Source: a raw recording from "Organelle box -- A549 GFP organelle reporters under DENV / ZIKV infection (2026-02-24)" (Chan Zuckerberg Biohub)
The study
Live human A549 lung adenocarcinoma cells, each well carrying one GFP-tagged organelle marker, are imaged in 3D every 6 h after dengue virus, Zika virus or no virus. For this marker there are 9 dengue fields (well C4), 9 Zika fields (D4) and 17 uninfected fields (A4, B4).

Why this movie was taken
It is one field of a systematic collection for comparing organelles across infection conditions, not chosen for what it shows. This is dengue well C4. Left: GFP-tagged ATG101, a marker for autophagosome formation sites, as the archive's maximum projection, which may not span the full cell depth (gamma 0.7, fixed contrast, brightest parts can saturate). Right: label-free phase of the same field, one plane. Spinning-disk confocal, 0.352 µm per pixel, so each panel is about 210 µm wide. Only 4 frames, at 0, 6, 12 and 18 h after the first; filming began a few hours after virus was added, dose not given. No channel reports which cells are infected. Cells can move, divide or detach unseen between frames. Bleaching, drift and focus are uncorrected; fields of one well may overlap and are not independent replicates.

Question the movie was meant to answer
In a dengue-exposed well, do the amount and distribution of the ATG101 signal, and the shape and number of the cells, change over 18 h, and if so how?

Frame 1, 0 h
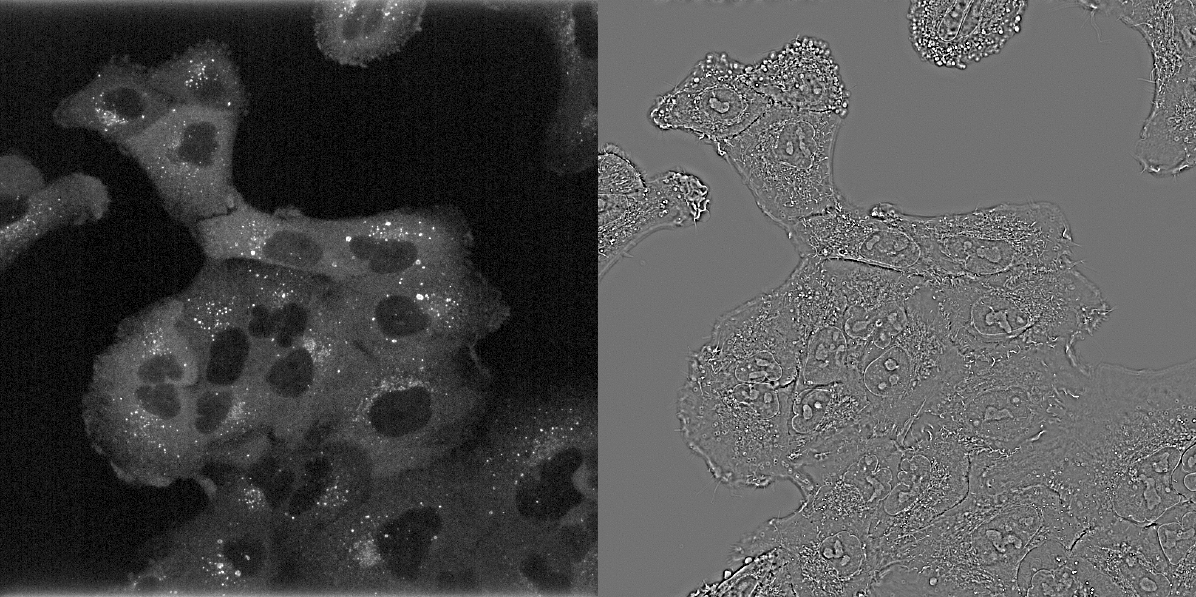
These A549 lung epithelial cells hold ATG101 mostly in reserve, as a diffuse cytosolic pool, with a minority concentrated in puncta. ATG101 pairs with ATG13 in the ULK1 complex, alongside FIP200. From other work, nutrient or energy stress releases this complex from mTORC1 restraint, and it gathers on or near the ER to start a phagophore; basal autophagy does the same at lower frequency. Dengue also depends on the ER, where it replicates, and can stimulate or block autophagy depending on cell type and stage, so the experiment asks whether these sites change as infection proceeds.

At this first time point the cells look viable: most are flat and joined in an epithelial island, with thin spread margins and clear nucleoli in phase. The tagged protein is depleted from nuclei, and its puncta cluster beside them, numerous in some cells and sparse in others. A few bodies reach about 2 µm, some ring-like; these are large for early initiation sites and could be later compartments or clustered protein. Several cells have lobed or multiple nuclei. The smaller cells at the island's tip are more granular and knobbly at their edges, perhaps thicker or stressed. Because infection is unmarked and began hours earlier, this is not an uninfected baseline, and puncta number alone cannot report autophagic flux.

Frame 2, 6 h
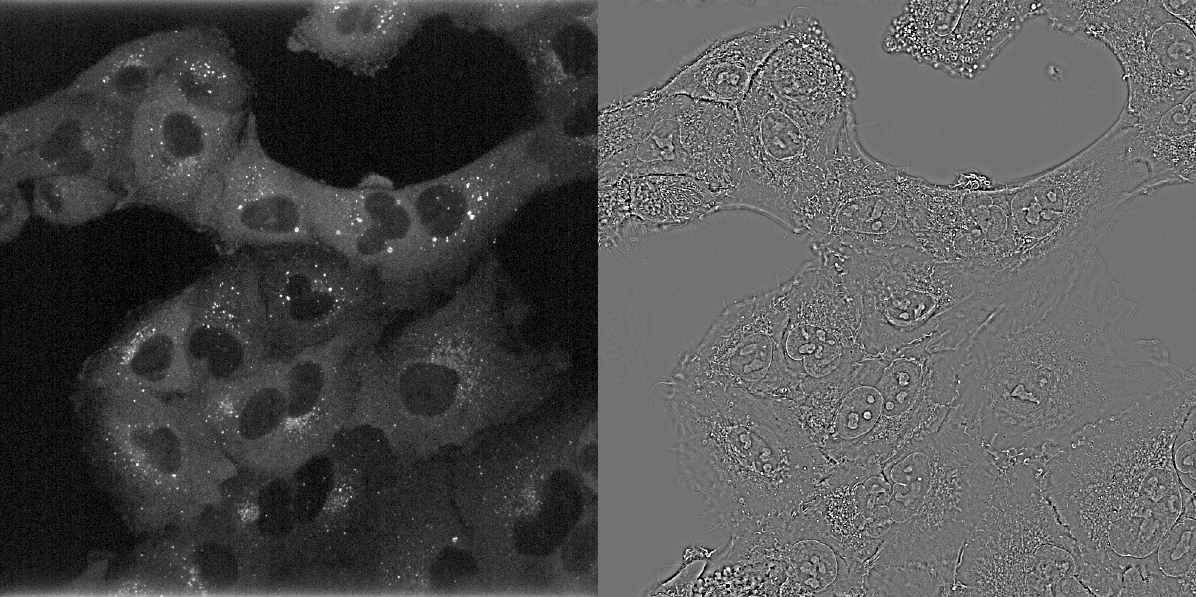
The cells spent these six hours migrating and joining up, while their ATG101 stayed split much as before between a diffuse cytosolic pool and puncta beside nuclei. The upper strip now reaches neighbours on both sides, forming a continuous bridge with a smooth, inward-curving free edge. Such edges usually carry actomyosin tension, though actin is not labelled here. The tip cells have flattened and lost much of their knobbly outline, which weakens the earlier suggestion of stress.

Puncta still differ from cell to cell: some cells hold scattered bright bodies, including ring-like ones about 2 µm across in the bridge, while others hold a fine one-sided cloud. In the large right-hand cell, probably the one with a tight nuclear cap earlier, this cloud now looks looser. The cytosol looks somewhat dimmer in several spread cells, which thinning or bleaching could explain. No widespread rounding or loss is visible, so there is no clear cytopathic effect or general burst of autophagosome initiation yet.

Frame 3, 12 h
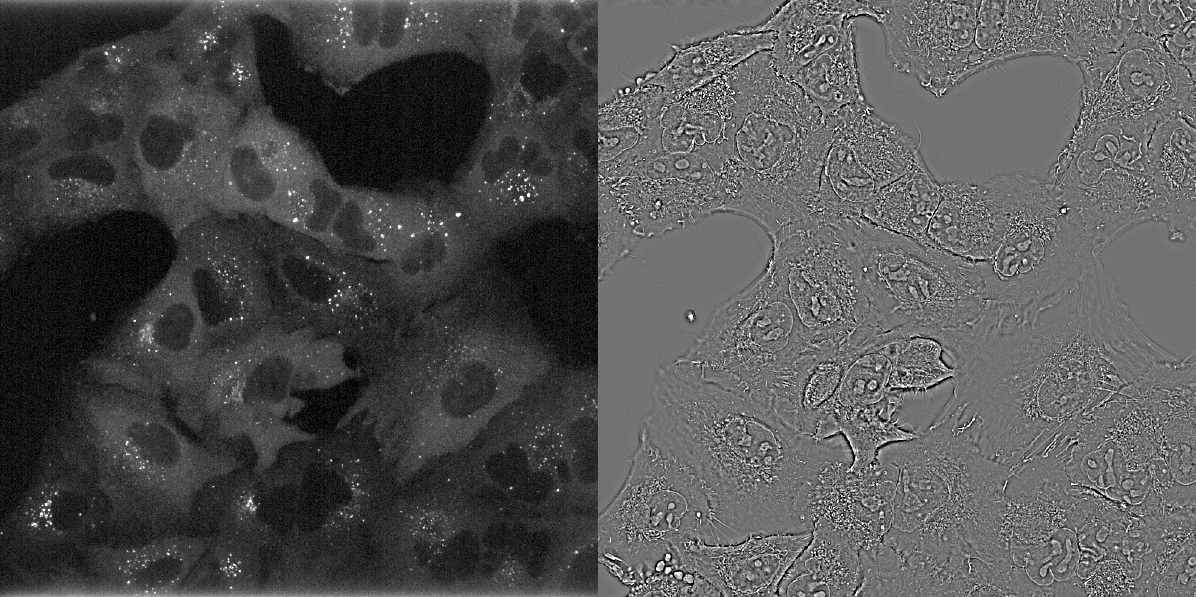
The epithelium is still closing ranks, but it has also torn or pulled open locally. Cells bordering the upper gap have advanced and met, shrinking it by about a third, and the bridge now joins the island more broadly beneath it. Inside the island, where two nuclei lay side by side at 6 h, a cell has drawn in its margin, leaving spikes and a new gap of about 270 µm²; the facing neighbour has a jagged edge. Only one of the two nuclei is visible now, so its partner may have died and detached, moved away, or be hidden by overlap. Retraction under tension, with points of adhesion holding on, fits the spikes, with or without loss of a neighbour. One such site cannot be attributed to dengue.

ATG101 remains a cytosolic pool plus puncta beside nuclei. The retracting cell keeps a fine one-sided cloud, with no obvious burst of puncta. The bridge's large ring-like bodies are less evident and compact puncta predominate, so those structures probably moved, remodelled or left the imaged depth. Bright clusters stand out in a few cells, including one at lower left, but others stay sparse. Puncta per cell area are unchanged from 6 h, at about 13 per 1000 µm², which argues against a synchronous, field-wide rise in initiation. Most cells remain spread.

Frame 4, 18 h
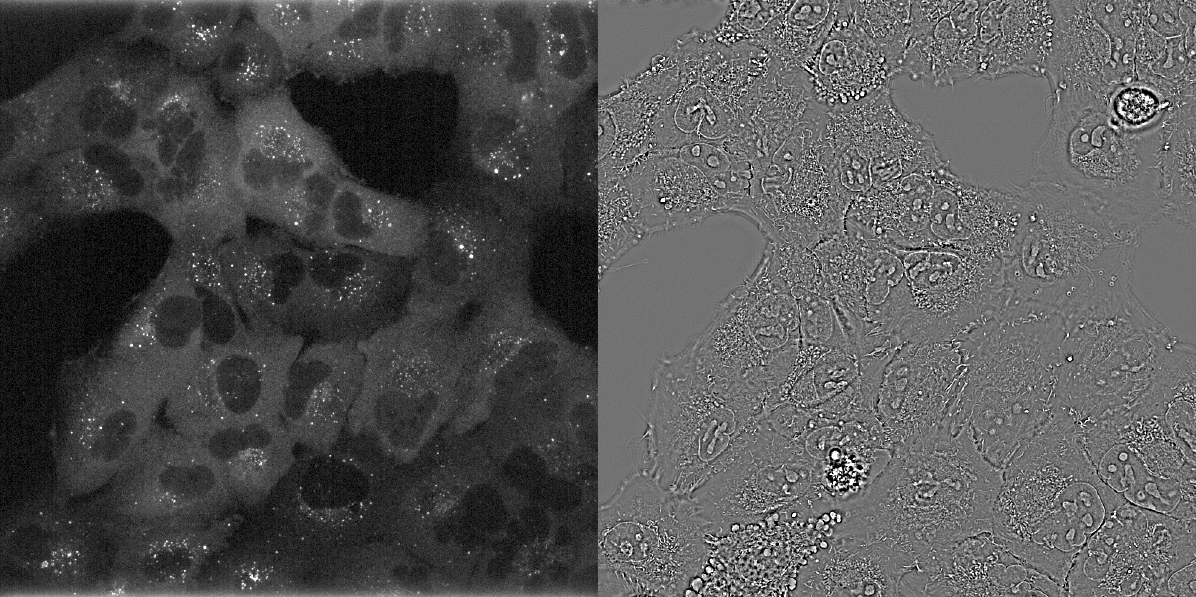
The island has closed its internal tear: spread cells now cover the site, and the upper gap has shrunk by another third. The opening was therefore temporary, but whether the retracted cell respread or neighbours replaced it cannot be told. A dark granular body now lies beside the closed site, so a cell may have died there, although intact nuclei and ATG101-filled cytosol surround it. Under the bridge, where one dim cell had a single nucleus, two nuclei now sit side by side in similarly dim cytosol, with puncta clustered on opposite sides. An unseen division would fit, though a neighbour could have moved in.

ATG101 remains mostly cytosolic, with perinuclear puncta. Bodies have become finer in much of the bridge, but the cell at its far end and the cell right of the upper gap still hold bodies of about 2 µm. Puncta per cell area have not risen, so initiation shows no field-wide surge.

Near the upper gap, a rounded, refractile cell is new. It shows little ATG101 above its surroundings, which fits a dying or detached cell better than a mitotic one, unless it lies outside the imaged depth. The vesicle-filled cell at the lower edge is less new: a bead-edged, vesicle-rich cell was there at every earlier time, so this may be the same cell moving further into view. Most cells stay spread. Rounded and vesicle-filled cells also occur in uninfected wells, and infection is unmarked, so no dengue effect can be assigned.

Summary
In A549 cells, ATG101 is held mainly as a diffuse cytosolic reserve. From other work, it acts with ATG13 in the ULK1 complex, which gathers at the ER to start phagophores. Throughout this movie the marker kept that arrangement: cytosolic, depleted from nuclei, with puncta beside them varying greatly between neighbouring cells. At 0 and 6 h, some cells, especially in the upper strip, carried bright bodies up to about 2 µm, some ring-like. By 12 h compact puncta predominated there, and by 18 h much of the bridge held finer ones, although a few cells kept large bodies.

Meanwhile the epithelium filled in, from about 57% of the field at 0 h to 70, 81 and 85%. By 6 h the strip had joined neighbours into a bridge. By 12 h cells had narrowed the upper gap, while inside the island one cell retracted beside a new tear and a neighbouring nucleus was no longer visible. By 18 h spread cells covered that site, with a dark granular body beside it. Most cells stayed flat and attached. A rounded cell appeared at 18 h; a vesicle-rich cell sat at the lower edge throughout. Infection in any of these cells is unknown.

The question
The movie answers partly. Detected ATG101 puncta rose from about 385 to 450 as cells filled the field, but per 1000 µm² of cell they fell from about 16 to 13 by 6 h, then stayed level. The median cytosolic signal stayed within about a tenth of its starting value. Three uninfected fields also lost puncta density over 18 h (by about 20–43%) and two other dengue fields did too (12–22%), so spreading, crowding, focus or bleaching suffices to explain the fall. Roughly 25 nuclei grew to nearly 40 by eye; division and immigration could both contribute. Shape changed mainly through spreading and one transient retraction. Uninfected fields also show filling in, retracted cells, rounded cells and vesicle-filled cells, so nothing here is specific to dengue. In dengue-infected A549 cells, others found autophagy markers changing at 12–24 h and cleaved caspase-3 rising at 48 h (PMC7766445); this movie may end before widespread death, and initiation sites do not measure flux. A small effect, or one limited to a few infected cells, remains possible and needs an infection marker and replicate wells.

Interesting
1. ATG101 formed large, sometimes ring-like bodies in the bridge (0–6 h), later less evident there. They could be protein clusters, ATG101 on enlarged compartments, or stalled autophagy sites. Similar bodies occur in uninfected cells, so they need no virus. Their identity is unknown. Test: frequent full-depth imaging with FIP200, WIPI2, LC3 and LAMP1, with and without bafilomycin.

2. Several cells had strongly lobed or multiple nuclei, notably at right at 12 h and upper left at 18 h. Uninfected fields show the same, which favours failed division or mitotic slippage in this aneuploid tumour line over virus-induced fusion. Overlap can mimic multinucleation. Test: DNA and membrane labels, imaging every few minutes, and counts across infected and uninfected wells.

3. The rounded cell at 18 h has ATG101 signal only about 10% above its surroundings, whereas two rounded cells in an uninfected field are two to three times brighter than theirs. A mitotic cell should concentrate its cytosolic pool while losing initiation puncta, because autophagy is repressed in mitosis (PMC7138195). This favours a dying or detached cell, with low confidence because it may lie outside the imaged depth. Test: full stacks, a death dye, caspase reporter and dengue NS3 or E staining.

